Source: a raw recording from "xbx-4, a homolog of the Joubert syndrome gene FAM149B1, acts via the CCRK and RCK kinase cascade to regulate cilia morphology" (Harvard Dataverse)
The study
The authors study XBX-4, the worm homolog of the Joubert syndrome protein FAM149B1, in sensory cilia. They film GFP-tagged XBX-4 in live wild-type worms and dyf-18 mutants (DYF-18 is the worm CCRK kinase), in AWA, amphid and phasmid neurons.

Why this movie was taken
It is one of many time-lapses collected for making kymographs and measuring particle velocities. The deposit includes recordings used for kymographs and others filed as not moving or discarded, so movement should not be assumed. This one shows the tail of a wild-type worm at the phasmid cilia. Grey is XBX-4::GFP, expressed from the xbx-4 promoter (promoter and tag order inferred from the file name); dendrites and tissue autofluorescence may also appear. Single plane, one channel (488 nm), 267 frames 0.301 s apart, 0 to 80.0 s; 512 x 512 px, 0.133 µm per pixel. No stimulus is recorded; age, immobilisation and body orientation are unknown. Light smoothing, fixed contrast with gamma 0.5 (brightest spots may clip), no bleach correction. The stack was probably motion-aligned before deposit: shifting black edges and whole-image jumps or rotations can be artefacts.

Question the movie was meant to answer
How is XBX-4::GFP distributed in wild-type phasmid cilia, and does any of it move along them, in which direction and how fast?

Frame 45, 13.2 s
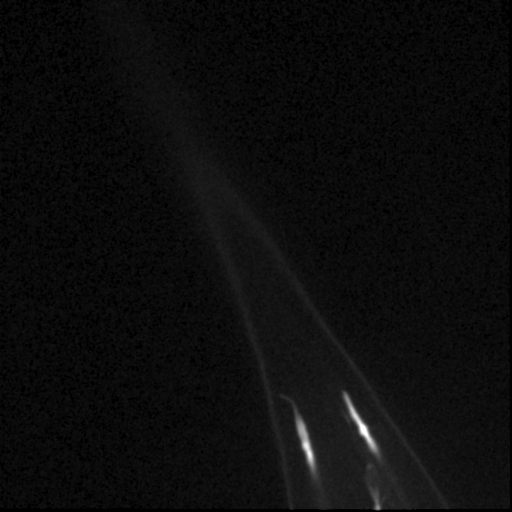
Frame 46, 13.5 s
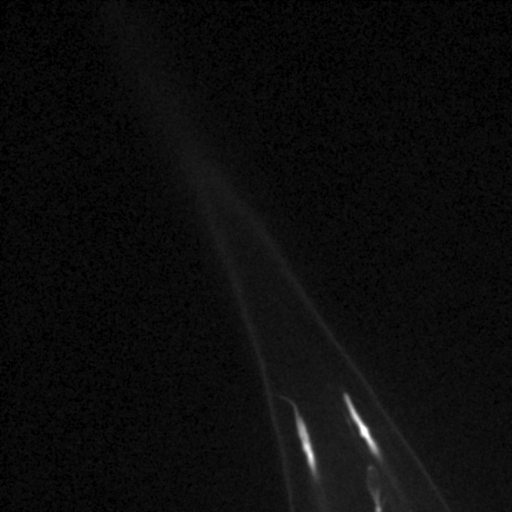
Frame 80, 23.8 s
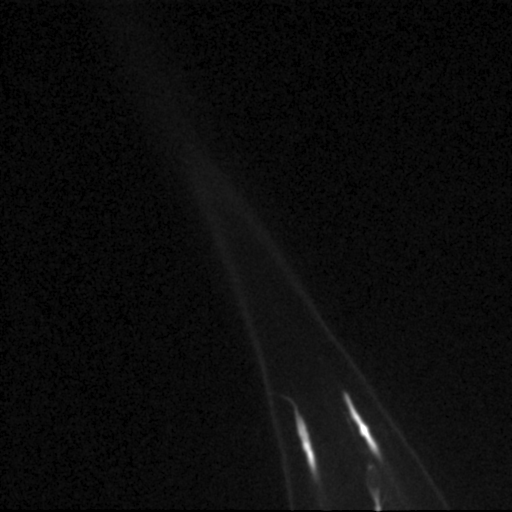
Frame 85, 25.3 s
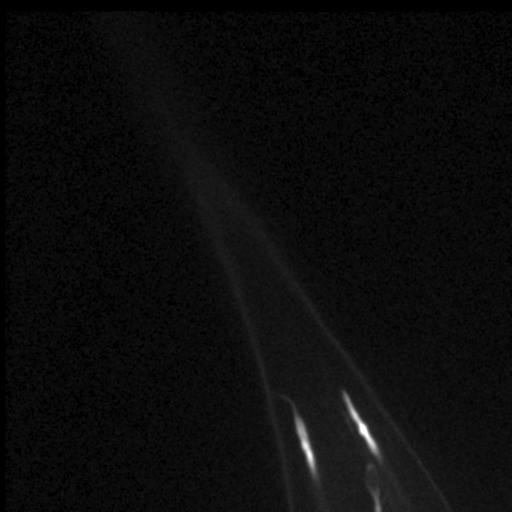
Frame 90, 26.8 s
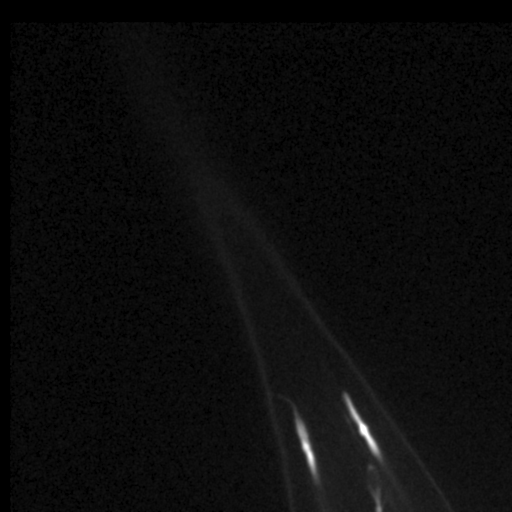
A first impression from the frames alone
Outward XBX-4 bands start slowly and speed up along the cilium. Seen in frames and recorded in the notes: weak bands, about 5% above their surroundings, leave the region just beyond the swelling. They creep at about 0.2-0.4 µm/s for the first micrometre, then cover the rest at about 0.5-0.75 µm/s. Several runs show this (about 13-22, 21-29, 57-62 and 69-75 s). At 69-71 s the band moves tailward while the swelling and tip shift bodyward together, so drift cannot produce it. Established: IFT trains accelerate as kinesin-II hands over to OSM-3. Inference: XBX-4, a Joubert-protein homolog, rides these trains as cargo or an associated factor. The slow launch could instead be a pause or loading step at the swelling. The low contrast makes the speed profile less certain than the direction.

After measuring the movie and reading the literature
Joubert protein may speed up along cilia
In one of the two cilium bundles of a worm's tail, faint waves of a Joubert-syndrome-related protein move outward and, averaged over the movie, about twice as fast further out as near the bright swelling, but no single wave shows this beyond chance.

The test that decides the wording went against the first reader. Single XBX-4 bands do not show a slow start beyond chance. Two of the four named bands (21-29 and 57-62 s) start slowly, but the same tracing finds a slow start in 61% of windows at random times, 48% of the time-reversed movie and 20% of simulated constant-speed bands. The band at 69-75 s, offered as drift-proof, starts fast.

What is left is a pooled result in one of two bundles. IFT trains supply the cilium from its base; in phasmid cilia they are known to start slowly in the transition zone and run faster beyond it. In the right-hand bundle, outward bands are visible after registration and before any directional filter, with outward power 1.6-1.8 times inward. Averaged over the movie, the signal moves at 0.32 µm/s at 0.8-2.0 µm from the swelling peak and about 0.66 µm/s further out, with near slower in 99.7% of resamples; none of 16 constant-speed simulations gave this. With the motion of both bundles regressed out, it is 0.35 and 0.73 µm/s, 93.8%. Against it, the last third of the movie shows 0.66 and 0.55 in a slightly different zone and an earlier small-window bootstrap gave only 70%.

It is not established in other animals. In zones fixed beforehand, none of three further wild-type movies is significant; the top bundle of wt_196 is suggestive (0.26 then 0.55 after its body movement, P 0.80; opposite order before it). Zones chosen after looking give P 0.85 and 0.96. wt_221, which looks like the same worm, is equivocal. The dyf-18 movies allow no statement.

Raw-data handling: the movie is smoothed, clipped at the swelling and motion-aligned. Clipping and jitter were simulated and do not create the pooled acceleration. Averaging over events could: a few events, or flicker of the swelling's edge, may set the near-zone speed. Single-plane projection cannot separate PHA from PHB cilia.

The likeliest explanation is that XBX-4 rides IFT trains. That is inference: no IFT marker or motor mutant was available, and the swelling's identity as the base is assumed. The rise here lies about 2 µm from the swelling peak, further than the roughly 1.1 µm published from the base, so the match is loose. The nearest paper, PMC11970479, reports the same kind of profile for IFT-A, IFT-B and the BBSome.

The authors deposited kymographs and velocities, so movement is theirs; their paper could not be read. The remaining new part is a possible speed profile for XBX-4 in one bundle.

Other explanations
1. Uniform outward speed, with the near-zone estimate set by swelling-edge flicker or a few events (about 20%). For: random-time tracing is slow first in 61%; flat near-zone curve in 25-80 s. Against: constant-speed simulations do not give it.
2. Pause or loading at the swelling edge, then uniform running (about 12%). For: IFT components pause at the base. Against: graded local speeds, but too coarse to exclude.
3. Two unresolved cilia (PHA, PHB) with different speeds, mixed in changing proportion (about 8%). Not tested; a single-cell promoter would be needed.
4. Tail motion, focus or alignment (about 4%). For: shifts up to 1.6 px, jump at 25 s. Against: regression.
5. Foreshortening of a tilted bundle in a single plane (about 1%): needs about 60 degrees of tilt. Not measurable without a z-stack.

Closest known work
Nearest: PMC11970479 (opened by passages), same phasmid cilia; IFT-A, IFT-B and BBSome speeds rise to about 0.4 µm/s in the first 0.6 µm of the transition zone, stay constant, then rise steeply after about 1.1 µm. Same: slow then fast. Differs: single-molecule tracking, other proteins, rise closer to the base than here.
PMC11043347 (opened by passages): kinesin-II 0.1-0.35 µm/s across the transition zone then faster; gradual replacement by OSM-3.
PMC7018031 (opened by passages): states the handover; in vitro study.
PMC13126320 (opened by passages): xbx-4 behaviour; no transport data in those passages.
PMC8692433 (source; tried, not available).
Left as new: at most, the same profile for XBX-4, in one bundle.

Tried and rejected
Free path tracing through the kymograph: locks onto bundle-wide flicker at 10-12 s and scores as high on time-reversed data. Seeded band tracing: rejected as evidence after its nulls. Small-window bootstrap: ordering only 70%. Fixed zones on wt_196 bottom and dyf-18_157: the synthetic control itself failed there. wt_203: speeds at the search limit. Motion as the cause: regressed out, result kept. One script failed before its nulls printed and was rerun. No claim is made on dyf-18.

